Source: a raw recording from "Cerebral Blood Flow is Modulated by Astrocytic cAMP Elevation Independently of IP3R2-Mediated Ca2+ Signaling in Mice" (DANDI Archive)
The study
The authors ask whether raising cAMP in mouse cortical astrocytes, which wrap the brain's blood vessels, changes vessel diameter, and whether this needs calcium release through IP3R2. bPAC, an adenylyl cyclase that makes cAMP under blue light, is expressed in astrocytes by AAV.

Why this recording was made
It is one of many, covering bPAC mice, controls, IP3R2 knockouts and other stimuli; it was not chosen for what it shows. An awake 12-week-old male bPAC mouse; the raw file lists strain Itpr2(tm1Kmik), but the caption does not say whether he is a knockout. Somatosensory cortex is seen from above by one-photon macroscope. Albumin-mScarlet labels plasma, so surface vessels are bright; astrocytes, cAMP and calcium are not shown. Left: fluorescence. Right: smoothed change from the first 14 s, black -5% to white +5%, mid-grey none. Bright lines along both walls mean widening, dark lines narrowing, one of each movement; slow even brightening of all vessels can come from background bleaching. Blue light 14.2-15.2 s; its camera leak can dim all vessels. Excerpt 0-89.4 s, about 0.6 s per frame (3 raw frames averaged), downsized; sideways shifts and broad brightness changes corrected. Scale not recorded; view possibly rotated or mirrored.

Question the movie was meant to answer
Does the diameter of surface vessels change after the blue-light pulse, and if so which vessels, in which direction and when?

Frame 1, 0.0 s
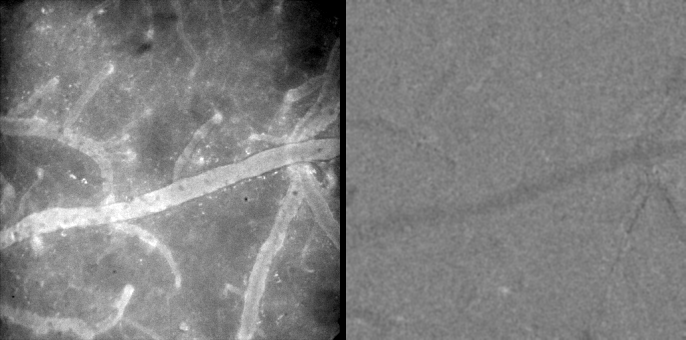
The pial vessels on the surface of somatosensory cortex carry the blood supply that astrocytes may be able to adjust. Fluorescent plasma fills a broad, smooth trunk crossing the field, side branches with bright blunt ends, probably where they dive into the cortex, and vessels passing close to or under the trunk. Arteries and veins are not labelled. The trunk could be a vein, but shape alone cannot settle it, and diameter responses should help, since arterioles have the thicker ring of contractile smooth muscle.

In arterioles, smooth muscle tone sets diameter: calcium drives contraction, while cAMP within the muscle relaxes it. Here, however, bPAC will raise cAMP in astrocytes, whose endfeet wrap the vessels and could signal to muscle through potassium, lipid mediators or adenosine. IP3R2 releases calcium from astrocyte stores, but this animal's genotype is uncertain.

Now, 14 s before light, the vessels are near their resting calibre. Thin dark lines along the vessels below the trunk's junction suggest they are slightly narrower than their baseline average, or slightly displaced, as spontaneous tone changes or movement in an awake mouse could produce. The trunk is faintly and evenly dimmer without wall lines, so it gives no evidence of constriction.

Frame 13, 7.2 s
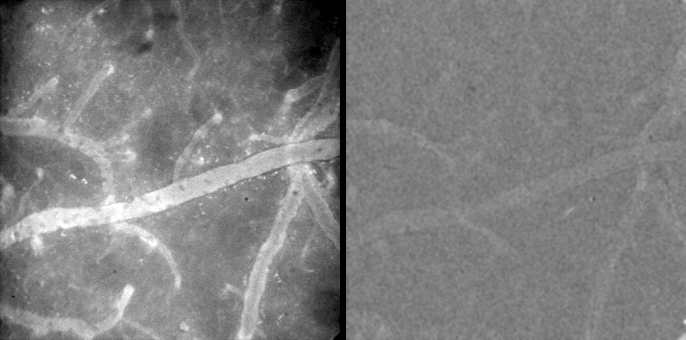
The pial vessels hold near their resting calibre, with only slight fluctuation. The branches below the trunk's junction lose the dark wall lines of the first second or two. One briefly shows a faint bright line along its wall near 3.6 s, then little remains, so any early narrowing relaxed within seconds. That fits small spontaneous changes in smooth muscle tone, perhaps tied to arousal or movement in this awake mouse, although slight tissue displacement could look the same. It sets the size of change that a light response must exceed.

By 7.2 s the trunk, its branches and the curved vessels on both sides of it are all faintly brighter across their width, without clear paired wall lines. Dilation is therefore not the likely cause. Background bleaching probably contributes, but the last step, within about a second, may also reflect a small focus shift. The blue light is still 7 s away, so bPAC-driven cAMP cannot explain any of this.

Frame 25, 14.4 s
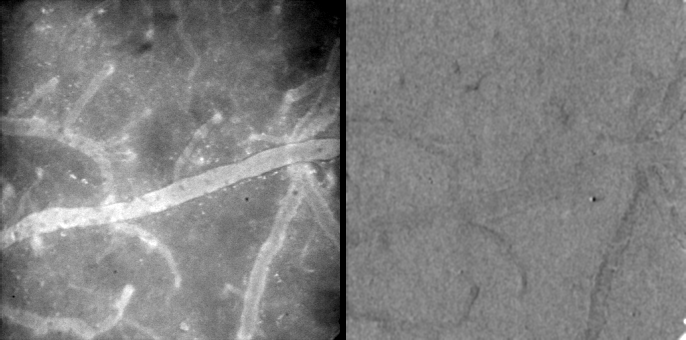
The trunk and its thin side branches go through one spontaneous swing of tone before the light. At 10.2-11.4 s both walls of the trunk's far stretch move outward, widening it by about 2-5%, while the blunt-ended branch widens by about 7% and the small vessel joining the far stretch is outlined too. By 12.6-13.8 s the trunk is back at rest, and the blunt-ended and small vessels show dark wall lines as they narrow slightly. Surrounding tissue hardly shifts and separate vessels change together, so their smooth muscle probably relaxed and contracted, as in spontaneous vasomotion. A light response must outlast or exceed this. The even brightening along the trunk fades by about 12 s, so I should not have favoured bleaching; a brief focus shift or plasma-signal fluctuation fits better.

At 14.4 s the blue light has just come on, and bPAC should be starting to make cAMP in astrocytes. The large branch below the junction darkens across its width, with fainter darkening of other vessels. This is not convincing constriction: light leaking into the camera can dim vessels this way, and a bright-dark pair at a small speck shows slight displacement. So short a time is also probably too little for astrocyte cAMP to change muscle tone.

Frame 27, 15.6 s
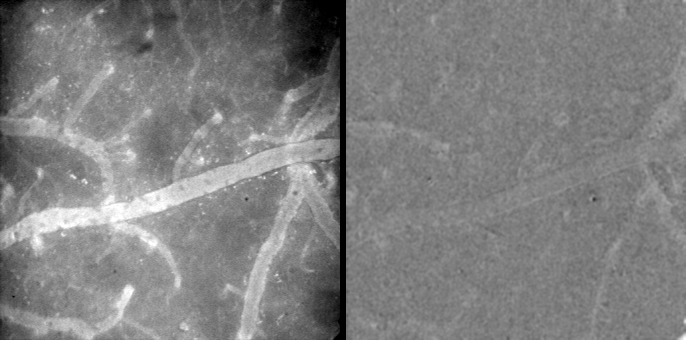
The pial vessels come out of the light pulse without a clear change in calibre. The darkening of the large branch below the junction has largely gone by 15.0 s, and by 15.6 s this branch, the trunk and the curved vessel on the far side are faintly brighter across their width. Smooth muscle constricting and then dilating is an unlikely cause, because the branch shows no matched wall lines. The trunk has a thin bright line along one wall and a hint of dark along the other, which suggests a small sideways shift. The brightening is similar in size to the fluctuation before the light, so focus or plasma signal could explain it, together with the end of any camera leak.

Astrocytes have probably begun to accumulate cAMP. In other work bPAC stays active for many seconds after blue light, so cAMP may keep rising in the dark. Any signal from endfeet to muscle has yet to show as a diameter change.

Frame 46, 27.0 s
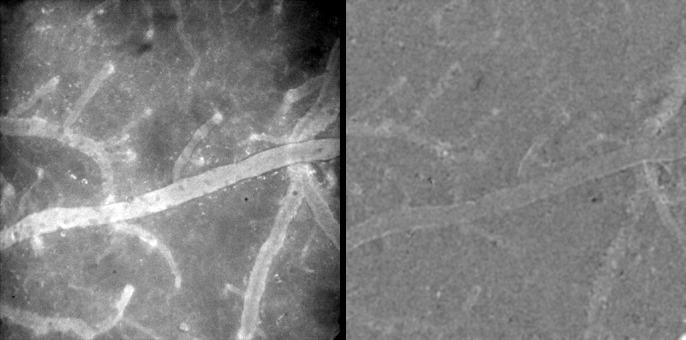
The trunk and its thin side branches begin to dilate about 3 s after the light ends, and they have not returned to resting calibre by 27 s. From 18 s both walls of the trunk's far stretch move outward; at 19-20 s it is about 4-10% wider, most at its far end, and the blunt-ended branch is about 13% wider. That is roughly twice the swing before the light. Both relax only partly by 23.4 s, and the branch is about 10% wider again at 25-27 s. Nearer the junction mainly one wall moves outward, while the other stays in place; a sideways shift should have carried both walls the same way.

Their smooth muscle is probably relaxing. A delay of a few seconds could suit endfoot signalling driven by astrocyte cAMP, but a brief tissue jolt at 16.2 s suggests the mouse also moved, and in other awake mice locomotion strongly dilates cortical arteries (PMC7556878).

The large branch below the junction and the curved vessel beyond the trunk brighten slowly across their width without widening, so bleaching, focus or plasma-signal drift is likelier there. Vessels without a diameter response are probably veins.

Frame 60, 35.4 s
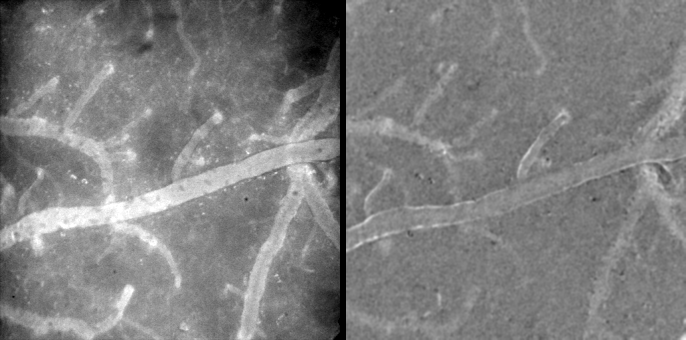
The trunk and its thin side branches deepen the dilation that began near 18 s, and are now at their widest so far, about 20 s after the light. They relax briefly at 29.4 s, then widen steadily from 32.4 s, with bright lines strengthening along both walls of the trunk's far stretch, round the blunt-ended branch and its tip, and along the small vessel joining the far stretch. By 35.4 s the far stretch is about 6-12% wider than before the light and the blunt-ended branch about 20%. Nearer the junction the trunk widens by about 3%, almost entirely by outward movement of one wall. The other wall does not move with it, so this is uneven widening more than displacement.

The large branch below the junction and the curved vessel beyond the trunk only brighten across their width, and their diameters stay within a percent or two of baseline. This contrast favours the trunk and thin branches being arterial, so I now lean away from calling the trunk a vein.

Their smooth muscle is probably relaxing. The slow build-up over about 20 s fits cAMP-driven endfoot signalling, but arousal or movement could also cause it.

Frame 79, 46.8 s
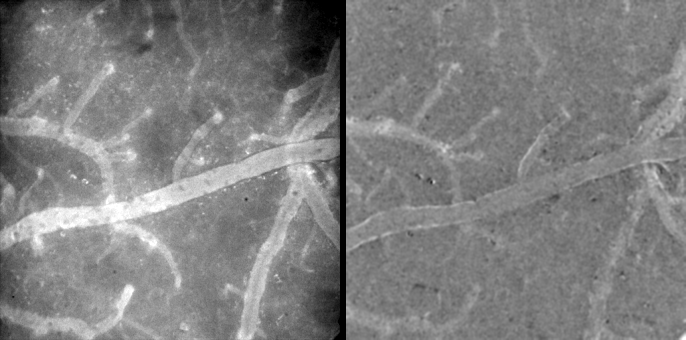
The trunk and its thin side branches stay dilated, with a swing in tone riding on top. They widen to a peak at 37-38 s, when the trunk's far stretch is about 8-16% wider than before the light and the blunt-ended branch more than 20%. At 40.8 s they relax, but about half of the widening remains. They widen again together by 43-45 s along the far stretch, the blunt-ended branch and the small joining vessel, then begin to relax at 46.8 s. Both walls of the far stretch and of the blunt-ended branch move outward each time, so the smooth muscle itself is probably changing tone.

The peaks are about 7-8 s apart. Spontaneous vasomotion near 0.1 Hz is known in cerebral arteries (PMC11023696), as smooth muscle tone fluctuates, so the swings need not come from cAMP. The raised level between them is a separate change: even the trough is wider than any point before the light. Astrocyte cAMP might lower average tone in this way, though sustained arousal could too.

The large branch and curved vessel brighten only across their width, still favouring an arterial trunk.

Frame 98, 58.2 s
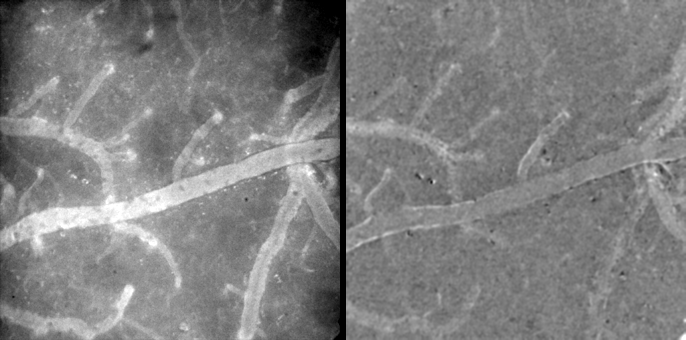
The trunk and its thin side branches reach their widest so far, then only partly relax. Paired wall lines build from 48.6 s along the trunk's far stretch, round the blunt-ended branch and its tip, and along the small joining vessel. At 53.4 s the far stretch is about 9-17% wider than before the light and the blunt-ended branch about 27%. They narrow by 55.8 s and partly recover by 58.2 s. Nearer the junction the trunk widens by about 5%, again mainly by outward movement of one wall.

This peak, about 8 s after the one near 45 s, supports vasomotion as smooth muscle tone rises and falls. The troughs at 40.8, 47.4 and 55.8 s all keep about half of the widening, so the vessels oscillate around a raised calibre. Astrocyte cAMP may lower the muscle's average tone through endfoot signals. Sustained arousal could too: the tissue jolts briefly at 50-51 s, probably as the mouse moves, just before this peak, and part of its height may come from that.

The large branch and curved vessel still lack clear paired wall lines, as expected of veins with little muscle.

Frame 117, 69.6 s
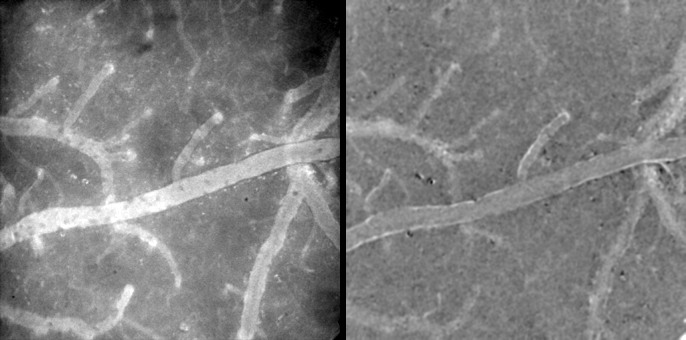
The trunk and its thin side branches go through another cycle of tone while staying wider than before the light. They peak at about 60 s, when the trunk's far stretch is about 8-12% wider and the blunt-ended branch about 25%, relax to about 3-4% and 11% by 64-65 s, then widen again to about 6-10% and 22% by 69.6 s. Paired wall lines fade and return together along the far stretch and the blunt-ended branch, and less clearly along the small joining vessel. Their smooth muscle seems to relax and contract in step, as expected of connected arterioles. Nearer the junction one trunk wall stays displaced outward even in the trough, as part of the same lasting dilation.

The peaks at 53.4, 60.0 and 69.6 s are 7-10 s apart, supporting irregular vasomotion. The trough near 64.8 s is the deepest since the main dilation developed, and the latest peak is lower than those before it, so the raised calibre may be starting to decline. Astrocyte cAMP might be sustaining it, but arousal could too.

The large branch and curved vessel still brighten only across their width, giving no clear sign of dilation.

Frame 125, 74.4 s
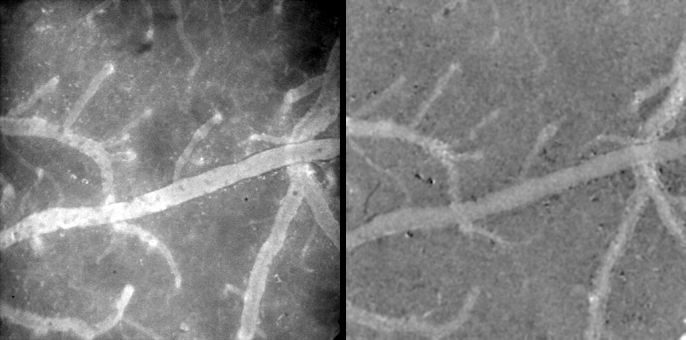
The trunk and its thin side branches lose their dilation as their smooth muscle probably regains tone, about 56-59 s after the light. Paired wall lines along the trunk's far stretch and the blunt-ended branch weaken by 72.0 s. The branch recovers weakly at 72.6-73.2 s, then loses its wall lines and bright tip by 74.4 s, when it and the trunk are back within about 1% of their pre-light diameter. The small joining vessel may go further: a thin dark line replaces its bright one, a hint of narrowing below baseline. The outward-shifted wall near the junction also returns, as expected if its line came from dilation of that stretch.

This is the first full return to resting calibre since the trunk began to widen at 18 s, so it probably ends the sustained dilation and is more than another vasomotion trough. Astrocyte cAMP may be falling, but that is a guess; arousal may also be waning. The large branch and curved vessel keep a high brightness across their width without widening, as does the trunk even while it narrows, so bleaching or focus drift is likelier than venous dilation.

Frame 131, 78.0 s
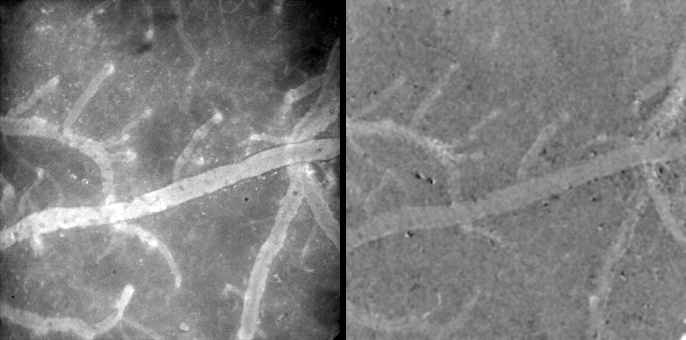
The trunk stays close to resting calibre about a minute after the light, but it and the blunt-ended branch do not settle fully. At 75.0 s the trunk is at its pre-light diameter, with a dark line along one wall. By 75.6-76.2 s both walls of the far stretch have moved outward again, widening it by about 2-3%, and the blunt-ended branch is about 12% wider, with both walls and its tip outlined. Both largely relax by 76.8-77.4 s and widen weakly again at 78.0 s.

These changes are smaller and faster than the earlier 7-10 s swings. Because the two vessels change together, smooth muscle tone probably contributes. The large and curved branches dim across their width at 75.0-75.6 s and brighten again soon after, so a small focus shift or movement may be mixed in. The small joining vessel loses its dark line by 75.6 s, which weakens my suggestion of narrowing below baseline.

The large branches' reversible dimming also argues against bleaching as the only cause of their brightness. No astrocyte cAMP effect can be separated here.

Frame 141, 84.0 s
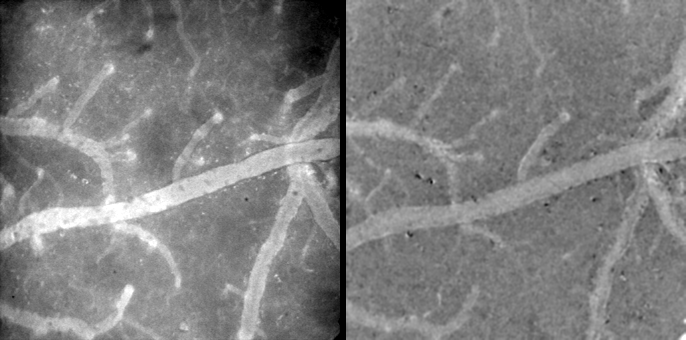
The trunk and its thin side branches stay close to resting calibre, and the large swings in tone have subsided for now, 63-69 s after the light. The dilating phase I thought might be starting at 78.0 s stays small: the trunk's far stretch reaches about 3% and the blunt-ended branch about 12% by 79.2 s, and both mostly relax by 80.4 s. Similar weak widening returns at 84.0 s. Between these, the trunk remains about 2% wider than before the light, so its muscle has regained most of its tone but probably not all. The trunk is also brighter evenly across its width, which does not report diameter.

The sustained dilation therefore ran from about 3 to 57 s after the light, with a small remainder afterwards. A temporary fall in smooth muscle tone driven by astrocyte cAMP could produce that course, but so could a bout of arousal, and one trial cannot separate them.

The large branch and curved vessel still only brighten across their width, giving no sign of venous dilation.

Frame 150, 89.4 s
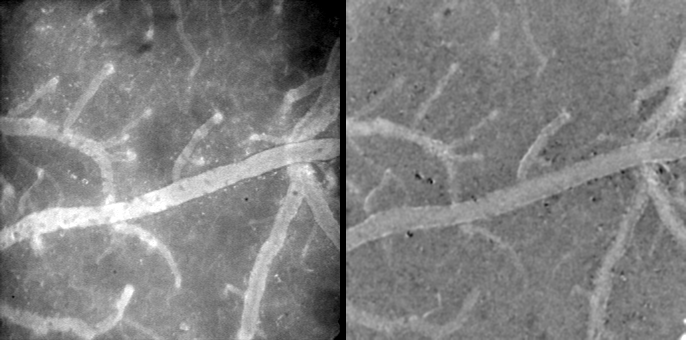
The trunk and its thin side branches probably begin to dilate weakly again as the excerpt ends, 73-74 s after the light. The blunt-ended branch nearly returns to resting calibre at 85.2 s, recovers by 85.8 s, then widens by about 17% by 88.8-89.4 s, with its walls and tip outlined. The trunk's far stretch widens to about 4-6% at the same time, both walls moving outward, and the small joining vessel is outlined. The vessels change together, as in the earlier swings, and both walls of the branch move outward, though one moves more, so displacement is not needed to explain it.

If this is renewed relaxation of smooth muscle, vasomotion has quietened and resumed, at a much smaller size than the swings near 37-60 s. Astrocyte cAMP could have enlarged those and raised their average level, but arousal could too, and this single trial with an uncertain genotype cannot show cAMP or IP3R2 dependence.

The large branch and curved vessel still brighten only across their width, so the clear calibre changes remain in the probable arterial tree.

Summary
Smooth muscle tone sets pial arteriole diameter, and astrocyte endfeet can influence that tone; here bPAC should raise astrocyte cAMP after the light at 14.2-15.2 s. Before light, the trunk and thin branches made one small swing, widening at 10.2-11.4 s and narrowing back by about 13 s. Dimming at 14.4 s was probably camera leak, and no clear diameter change followed by 15.6 s. From 18 s the trunk and the blunt-ended thin branch dilated together, reaching about 4-10% and 13% by 20 s, relaxed only partly, then widened further from 32 s, with the small joining vessel outlined too. The dilation lasted until about 72 s, with swings on top: peaks near 38, 45, 53.4, 60 and 69.6 s, and troughs that mostly kept about half of the widening. At its widest, 53.4 s, the trunk's far stretch had widened by about 9-17% and the blunt-ended branch by about 27%. Both returned to resting calibre at 74.4-75 s, stayed only slightly wide to 84 s and began to widen weakly by 89.4 s. The large branch and curved vessel brightened without widening, as veins with little muscle might. A sustained fall in arterial tone, with vasomotion riding on it, is the simplest reading; cAMP or arousal could lower the tone.

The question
Yes: the probable arterial tree widens after the light. The trunk, most clearly its far stretch, and the blunt-ended branch dilate from about 3 s after the pulse and stay wider until about 57 s after it; the small joining vessel follows less clearly. I saw no sustained narrowing, and the large branch and curved vessel stay within a few percent of baseline. Both walls of the far stretch move outward, so displacement does not explain it. Vessel types are inferred. Two other bPAC recordings, one from the same mouse, also show arteries about 10-20% wider for tens of seconds, although both were drifting wider before the pulse; a third could not be measured. In two control recordings the measured large vessels show brief swings but no sustained widening. This supports a bPAC-dependent response but does not prove it here: the mouse seems to move at 16.2 s, there are only 14 s of baseline, and IP3R2 dependence cannot be judged.

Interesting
1. The trunk and blunt-ended branch swing together about every 8 s, on a raised calibre, and a smaller swing came before the light. Shared vasomotion could result from electrical coupling along the vessel wall or a common arousal drive; brief tissue jolts precede the onset and the largest peak. I am confident of the swings, less of their cause. Long recordings before light, with pupil and locomotion tracking, could separate these.

2. The trunk's far stretch widens by 9-17%, its middle by 2-4% and the stretch by the junction by about 5%, there almost entirely through one wall. Muscle tone or astrocyte influence may vary along one vessel, or crossing vessels and tissue may hold one wall in place. I am confident of the difference, not of its cause; measuring diameter along the trunk over repeated trials, then mapping bPAC expression and smooth muscle actin, would test this.

3. The large and curved branches brighten across their width, yet dimmed around 75.6 s while the blunt-ended branch widened. Plasma fraction or venous blood volume may follow arteriolar tone, but the pairing does not hold consistently over the other swings, so a focus shift is likelier. My confidence is low; two-photon stacks with separate plasma and red-cell labels would distinguish them.

